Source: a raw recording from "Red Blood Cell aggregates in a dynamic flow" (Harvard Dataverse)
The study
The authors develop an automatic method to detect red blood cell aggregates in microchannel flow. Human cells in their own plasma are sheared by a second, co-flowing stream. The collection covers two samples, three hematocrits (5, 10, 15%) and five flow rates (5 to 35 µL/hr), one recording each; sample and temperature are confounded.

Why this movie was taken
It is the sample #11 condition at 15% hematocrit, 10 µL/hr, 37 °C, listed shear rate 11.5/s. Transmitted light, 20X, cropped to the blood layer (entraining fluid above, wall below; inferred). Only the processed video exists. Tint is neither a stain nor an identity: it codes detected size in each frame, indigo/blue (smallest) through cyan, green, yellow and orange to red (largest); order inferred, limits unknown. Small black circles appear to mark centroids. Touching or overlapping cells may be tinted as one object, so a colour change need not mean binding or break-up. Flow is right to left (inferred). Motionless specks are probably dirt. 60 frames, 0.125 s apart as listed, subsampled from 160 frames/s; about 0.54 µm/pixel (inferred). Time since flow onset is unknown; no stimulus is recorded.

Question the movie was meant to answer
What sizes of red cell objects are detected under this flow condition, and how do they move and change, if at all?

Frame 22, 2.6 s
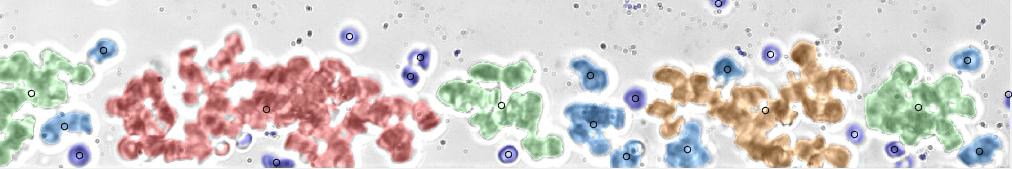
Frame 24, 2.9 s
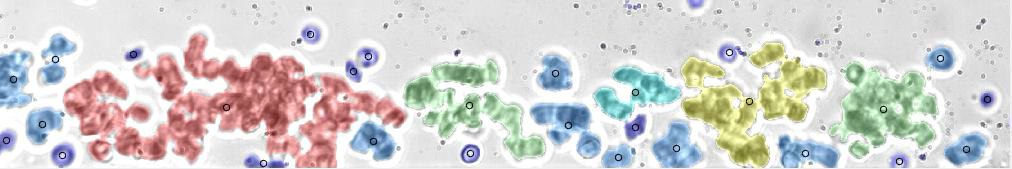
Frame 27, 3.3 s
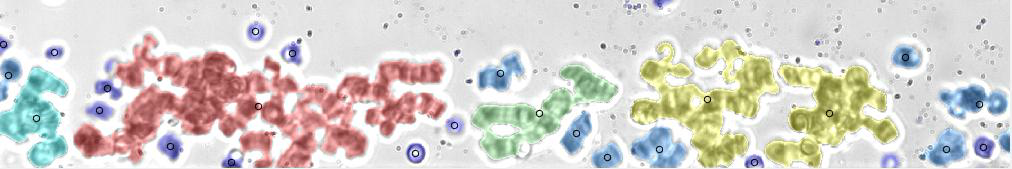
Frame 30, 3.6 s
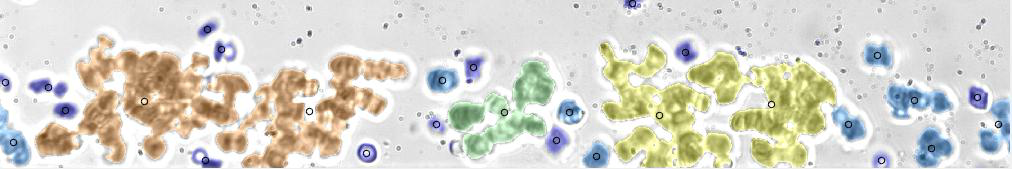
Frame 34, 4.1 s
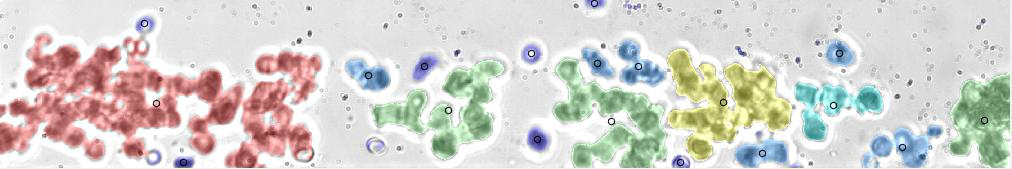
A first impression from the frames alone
A tumbling disc implies shear across depth several times stronger than the visible in-plane gradient. Note 9 records a free disc turning from face-on to nearly edge-on within 0.3 s. That is about 1.5 rad at roughly 5 rad/s. A freely rotating rigid disc cannot turn faster than the local shear rate, and face-on is its slow orientation in depth shear, so local shear should be at least about 5/s. The in-plane gradient is only about 0.5 to 1/s. Turning from face-on to edge-on also needs an axis lying in the image plane, which points to shear along the viewing direction. Inference: much of the force on aggregates may act across the unseen depth, which would partly explain the mismatch with the listed 11.5/s. A collision or cell deformation could also turn the disc.

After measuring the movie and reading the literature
A flipping red cell suggests shear across depth
One lone red blood cell beside the aggregates turned over like a coin three times, about 11 frames apart, in a pattern best explained by flow speed changing much faster through the unseen depth than across the picture; only some of the other free cells showed the same.

A red cell in dilute plasma behaves nearly as a rigid disc: it dwells with its face across the velocity gradient, then flips quickly. Seen along the gradient it should look round for long, become a bar briefly, and become round again.

The free disc above the aggregates does this. The first reader saw one turn. Followed for 27 frames, the cell is edge-on three times, at frames 18, 29-30 and 40-41, with near-round dwells between. The bar leans alternately to either side of the vertical, as expected for an orbit precessing about an in-image axis across the flow. A second disc, at less than half the speed, is edge-on twice with the same interval and alternation.

The limits come first. No depth-resolved measurement exists, so the cause is inferred. When the same model test is run on all 18 tracks of at least 7 frames, depth shear wins in 6, in-plane shear in 6, and neither in 6; only 6 of 18 show a fast flip. Median tilt speed is under 1 rad/s. Depth shear wins in all four outer-edge tracks of 10 or more frames, but three short outer tracks and three lower-wall tracks go the other way. The claim is therefore kept for disc A, with the second disc in support.

For disc A the case is good. Depth-only shear fits with 7.7/s and R2 0.78, in-plane-only with 0.44; with both allowed, the in-plane part is 0.7/s. The fit identifies the right shear in three of three synthetic tracks, and a fit to the first 17 frames predicts the next flip within about 1.5 frames. The in-plane gradient measured beside the cell is within 0.8/s. Free cells at the same image height differ fourfold in speed, which implies different depths. The discs' speeds suggest they lie within about 10 um of a surface (inference).

A neighbour comes close during the second flip only. The 25% lengthening of the edge-on cell is unexplained: optics or mild deformation could cause it. Three tracks in two other movies flip too, too few and too coarse to count as a replicate.

The wider inference is not shown. Shear near a wall says little about aggregates, which may span mid-depth. Nor is the listed 11.5/s explained: in the sister paper the rate is the in-plane slope at mid-plane, and the observed speeds look too low for the nominal flow, so time base or flow may be off. The ratio survives that doubt; absolute rates do not.

Flip-flopping red cells viewed along the gradient near a wall are already described (PMC8767062). This is a small new case of a known behaviour, useful as a caution when one shear rate is assigned to a movie.

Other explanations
1. Collision or hydrodynamic kick from a neighbour (about 10% for A). A neighbour nearly touches at f32-33, but the turn starts at f28 with centres about 36 px apart, and the flips at f18 and f40 have no contact. It may have altered the second flip.

2. In-plane shear (about 3% for A; open for others). For A the fit is poor and the local gradient too small. Near the lower wall it fits three tracks well (R2 0.88-0.93 against 0.16-0.42), though at 3.4-6.6/s, above the gradient measured there; so those fits are not fully explained.

3. Deformation or focus change imitating tilt (about 6%). The 25% long-axis growth is unexplained; a periodic return to a round ring with alternating axis argues against it as the main cause.

4. Overlay, projection or sampling artefact (about 1%). The shape change is in the grey image, including f28 where the detector missed the cell. Tilt is itself read from a projection, so the sign of tilt is lost. At 8 frames/s the 11-frame interval is well sampled, with smooth intermediate shapes, but faster cells could be aliased.

5. Time-base error. The depth/in-plane ratio is unaffected, but absolute rates scale. The observed 60-75 um/s looks too slow for 10 uL/hr of blood plus PBS at 4x in a 110 x 60 um channel (inference).

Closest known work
PMC8767062 (opened) is nearest: single human red cells, seen along the flow gradient near the bottom wall, flip-flop periodically between orbital angles +/-phi at low shear. Same: viewing direction, near-wall location, rigid-like precessing motion. Differs: high-viscosity medium, imposed known shear, no aggregates, shear not inferred from the cells. It cites Goldsmith and Marlow 1972 on red cell rotation in dilute suspensions (not opened).
PMC6053157 (opened): same group and type of set-up; in-plane mid-plane shear only; notes depth overlap.
What is left as new: only the instance, one or two cells in this assay whose flips indicate depth shear above the visible gradient.

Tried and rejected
- First Jeffery fit script returned nothing; rewritten.
- All-track model comparison: split 6/6/6, so a general claim for free discs was dropped.
- Edge-on axis histogram: mostly near-horizontal; cannot separate rolling in depth shear from in-plane alignment.
- Near-wall disc f50-60: neither model fits (R2 0.37 and 0.49).
- Track f1-16 stays partly edge-on throughout (AR 0.56-0.76): not every disc flips.
- Comparing image gradients with listed shear rates: time interval and scale too uncertain.

